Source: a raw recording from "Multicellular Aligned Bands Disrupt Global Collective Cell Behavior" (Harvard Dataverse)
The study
The authors confine primary pig aortic valve interstitial cells to circular collagen islands, nominally 400 µm across, printed on soft (~20 kPa) polyacrylamide gels, and follow how the cells behave as a group over days.

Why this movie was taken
It is one of several islands imaged daily with calcium depleted by 1 mM EDTA, a calcium chelator, from 24 or 48 h after seeding. Calcium is needed for cadherin-based cell-cell adhesion. Here EDTA is present from 48 h to the end; its addition is inferred to come just after frame 2, so frames 1-2 are before and 3-4 after. Cell type is inferred from the paper, treatment group from the authors' slides and dose from the paper. Grey is 20x phase contrast; there is no fluorescent marker. Four frames at 0, 23.9, 47.1 and 70.8 h (culture days 1-4; day 1 is about 24 h after seeding). Field 694 µm, 0.70 µm per pixel. Frames are binned, background-evened and not registered; position, focus and contrast vary, and single cells cannot be followed between frames. No untreated island is shown alongside.

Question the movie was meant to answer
How do the coverage, shape and arrangement of cells on the island compare before and after calcium depletion?

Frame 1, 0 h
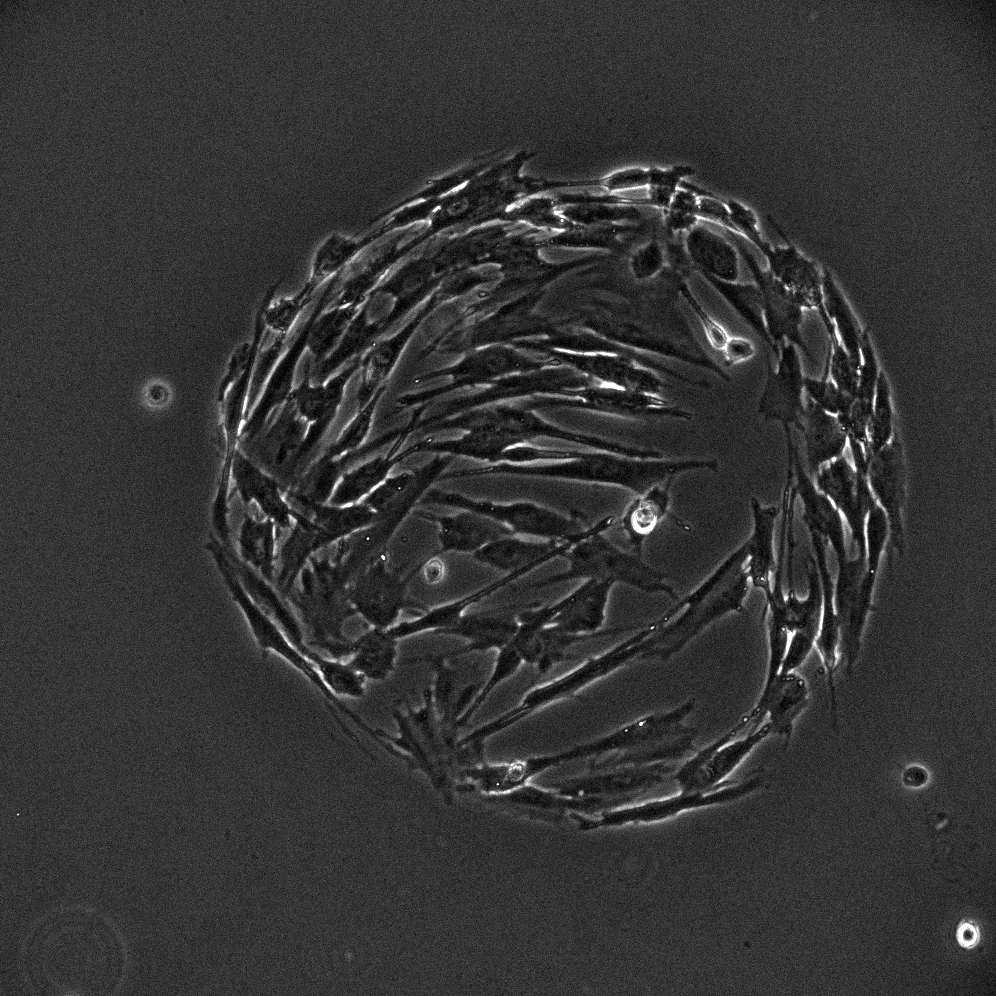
Valve interstitial cells are the fibroblast-like cells that maintain the aortic valve's matrix. They grip collagen through integrins, pull on it with actomyosin, and can join neighbours through cadherins, whose extracellular domains need calcium to stay rigid and bind. Here the printed collagen gives them a round foothold on a soft gel that otherwise offers little to adhere to, so the group must organise within a boundary. EDTA will later test how much of that organisation depends on calcium, though integrins also need divalent cations, so a loss of cell-cell adhesion would not be the only possible effect.

About a day after seeding and before any EDTA, the cells have attached, spread and polarised into spindles but have not yet filled the island. Those at the rim lie along its curve in a crowded band, probably guided by the adhesive edge. Inside, cells line up in local bundles that cross the island, with bare collagen still open between them, especially toward the right and lower right. Many touch side by side or through long processes, but phase contrast cannot show whether cadherin junctions have formed. A few rounded, bright cells on the island could be dividing, poorly attached or dying; the few off it are isolated and unspread, consistent with a non-adhesive surround.

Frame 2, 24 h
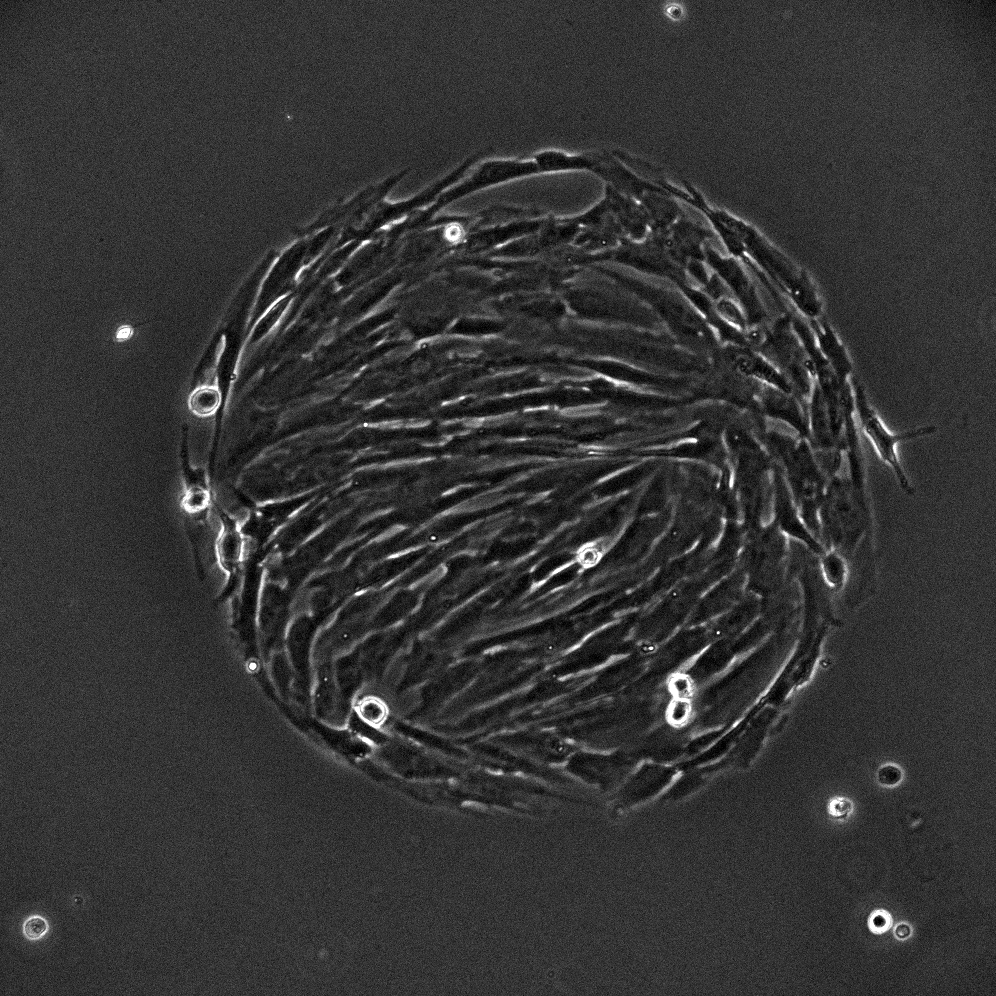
The valve cells have closed most of the bare collagen, turning a loose network into a nearly continuous sheet before any EDTA. Spreading and migration into the gaps probably contributed, as did division: a pair of touching round cells in the lower right interior looks like a late mitosis, though one daily frame cannot confirm it.

As they packed together, the interior cells became slender and closely parallel. They run across the upper middle and obliquely through the lower half, turning where they meet the circumferential rim band on the right. Elongated fibroblast-like cells commonly align when crowded, through mutual steric guidance and contractility, so this order need not depend on cadherins. While other gaps closed, a smooth-edged opening about 115 µm long appeared beneath the top rim, where cells largely covered the collagen a day earlier. A cell strand now bridges the bare substrate there, suggesting that cells parted or moved away under tension along the edge.

Several cells at the left margin are rounded, perhaps dividing or weakly attached, and a branched cell reaches past the right rim, so confinement already leaks slightly. This dense, aligned layer is the baseline for calcium depletion.

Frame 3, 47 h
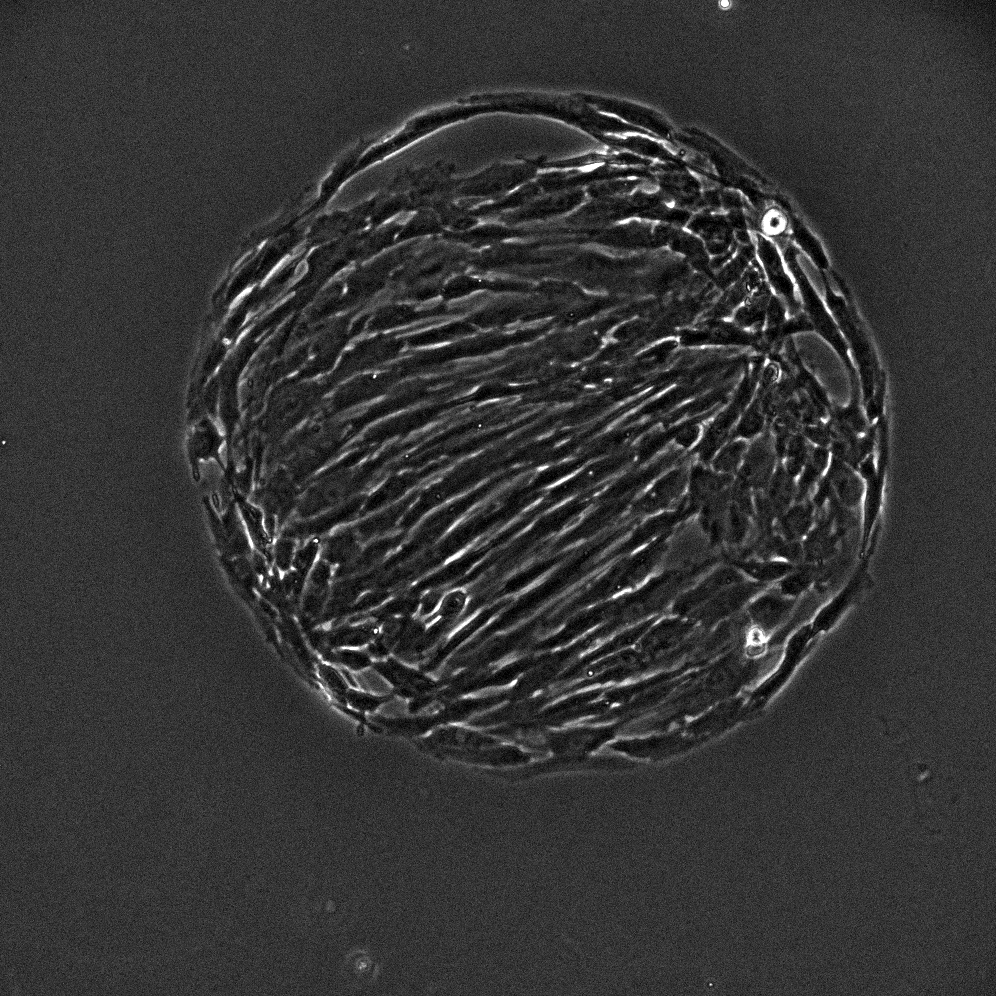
The valve cells have remained a cohesive, aligned sheet through roughly a day of presumed EDTA exposure. They have neither rounded up en masse nor left the island, so attachment to collagen evidently holds. Interior alignment has become more uniform: slender cells now share one oblique axis across most of the centre, while those toward the right rim are shorter and mixed in direction. Contact guidance and crowding can sustain order without cadherins; in rat embryonic fibroblasts on circular patterns, the chelator EGTA left rim cells circumferential and single-cell traction unchanged (PMC8478414). Fewer cells are rounded on the island, and most loose cells around it are gone too, as a medium change would produce.

The rim and interior have separated further. The opening beneath the top rim has lengthened to about 190 µm, and clear windows now lie inside the right rim. The left rim has a small break in its outer strand, with cells still continuous behind it. The smooth, arched strands elsewhere suggest cells still linked end to end under tension. Weakened lateral adhesion could let contractile cells part here, but the top gap predates EDTA, and with no untreated island ordinary contraction is equally possible. Chelation may also be partial, since common media contain more than 1 mM calcium.

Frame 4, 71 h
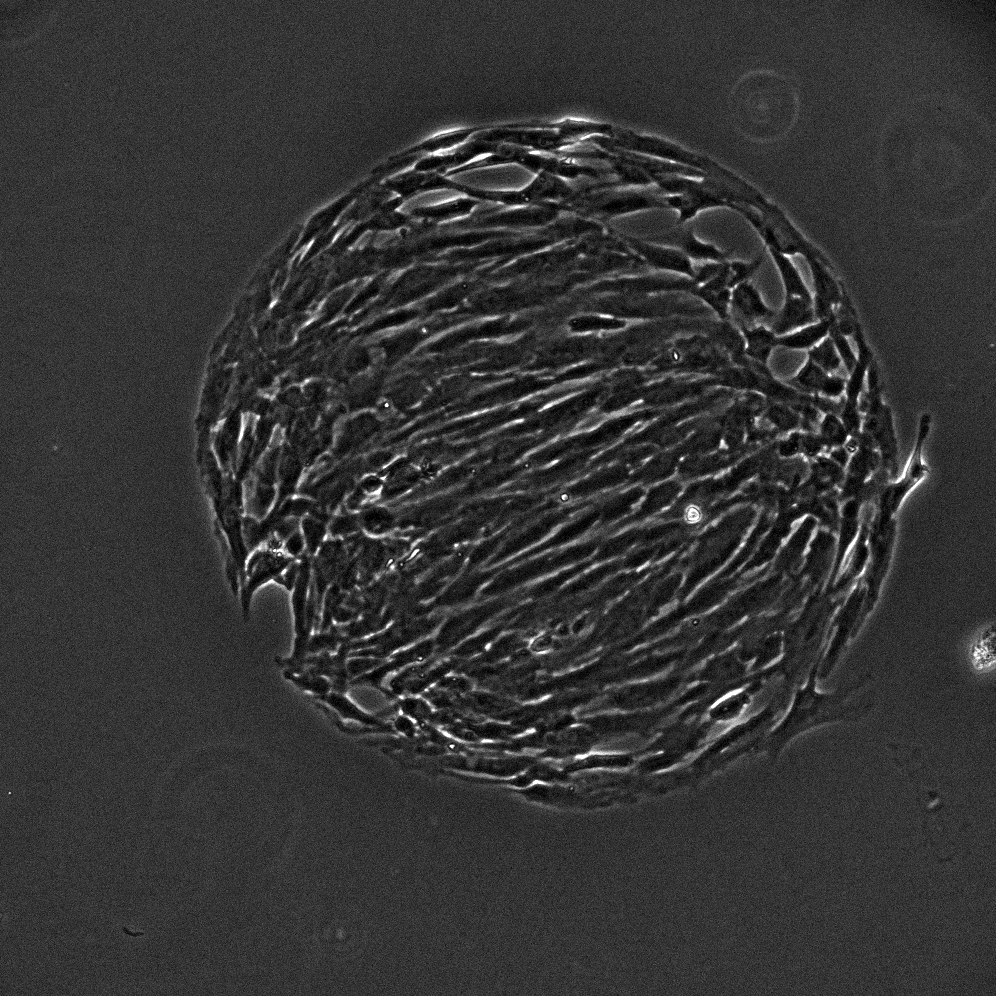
The valve cells still hold together as an aligned sheet after about two days of presumed EDTA, but the rim is no longer intact at the lower left. Slender interior cells keep a common oblique axis, now reaching into the lower right, while cells beside the right rim remain short and mixed and those at the lower left are shorter and less ordered. Sustained order favours crowding and contact guidance, although incomplete chelation could also have spared cadherins.

Gaps are being remodelled, not simply growing. Cells now cross the large top opening, leaving small windows, while a new opening about 85 µm long has appeared inside the upper right rim, beside windows like those of the day before. Rim and interior are therefore not separating progressively all round. At the lower left the rim has broken, leaving a concave notch about 55 µm across between two pointed ends, as expected if contractile cells retracted after losing a neighbour or their collagen grip. It lies below the small break seen earlier in the left rim, and daily frames cannot show whether one grew from the other.

A branched cell at the right, and a broad, thin extension at the lower right, reach beyond the boundary, perhaps onto cell-deposited matrix. Without an untreated island, EDTA and ageing cannot be separated.

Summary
Valve interstitial cells grip the printed collagen through integrins and pull with actomyosin, so adhesion, crowding and the island edge together shape the group. At 0 h, about a day after seeding, the cells were spread spindles in a loose network, with a circumferential rim band and much bare collagen inside. By 24 h they had nearly filled the island, probably by spreading, migration and division, and had become slender and locally parallel, while one clear opening had formed beneath the top rim.

At 47 h, roughly a day into presumed EDTA, the sheet remained attached and most interior cells shared one oblique axis. The top opening had lengthened from about 115 to 190 µm, windows lay inside the right rim, and the left rim had a small break. By 71 h cells crossed the former top opening, a new gap lay inside the upper right rim, and the lower left rim had broken into a notch about 55 µm across. The group kept its footprint and order while its margin was remodelled, without showing which changes EDTA caused.

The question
Partly answered. Before depletion, coverage rose from loose (0 h) to nearly complete (24 h). Afterwards (47 and 71 h) it stayed high, with gaps concentrated near the rim. The cells stayed mostly elongated, although some near the right rim at 47 and 71 h and at the lower left at 71 h were shorter. Interior alignment rose mainly before EDTA, rose a little more by 47 h and then held. The outline stayed round apart from the small left break at 47 h and the notch at 71 h.

The layer therefore did not collapse or scatter under presumed EDTA. Three other islands treated from 48 h also stayed covered, and one already had an open wedge in its rim before EDTA, so a notch is not specific to depletion. Two islands treated a day earlier had thinned to mostly separate spindles by the same culture day. This suggests that established groups tolerate depletion better, although those islands were smaller and possibly in another well. Without an untreated island, a junction marker or a free-calcium measurement, this cannot show that cadherin adhesion was lost, that alignment is independent of it, or that EDTA caused the rim defects.

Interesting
1. Alignment seems to falter where the shared interior axis meets the curved rim: at the right and lower left at 47 h, with gaps or a notch near these regions at 71 h. These may be orientational defects that concentrate stress. Confidence is low to moderate, since the top opening does not fit neatly. Orientation mapping with traction microscopy on many islands, treated and untreated, would test it.

2. Rounded cells on the island fell from about seven at 24 h to two at 47 h and one at 71 h. Loose cells around the island fell together with them, from seven to one by 47 h, which favours washing away at the presumed medium change. Reduced division from crowding remains possible; on another 48 h island, paired round cells were still present after EDTA. The drop is clear, its cause is not. EdU, phospho-histone H3 and death markers would help separate these.

3. A branched cell reached beyond the right rim at 24 h, before EDTA, and another, or the same one, did so within about 40 µm of that place at 71 h. Local adhesive leakage or deposited matrix could permit this, so escape need not reflect calcium loss. Confidence is moderate for the recurrence and low for the cause. Collagen and fibronectin staining with hourly imaging would test it.

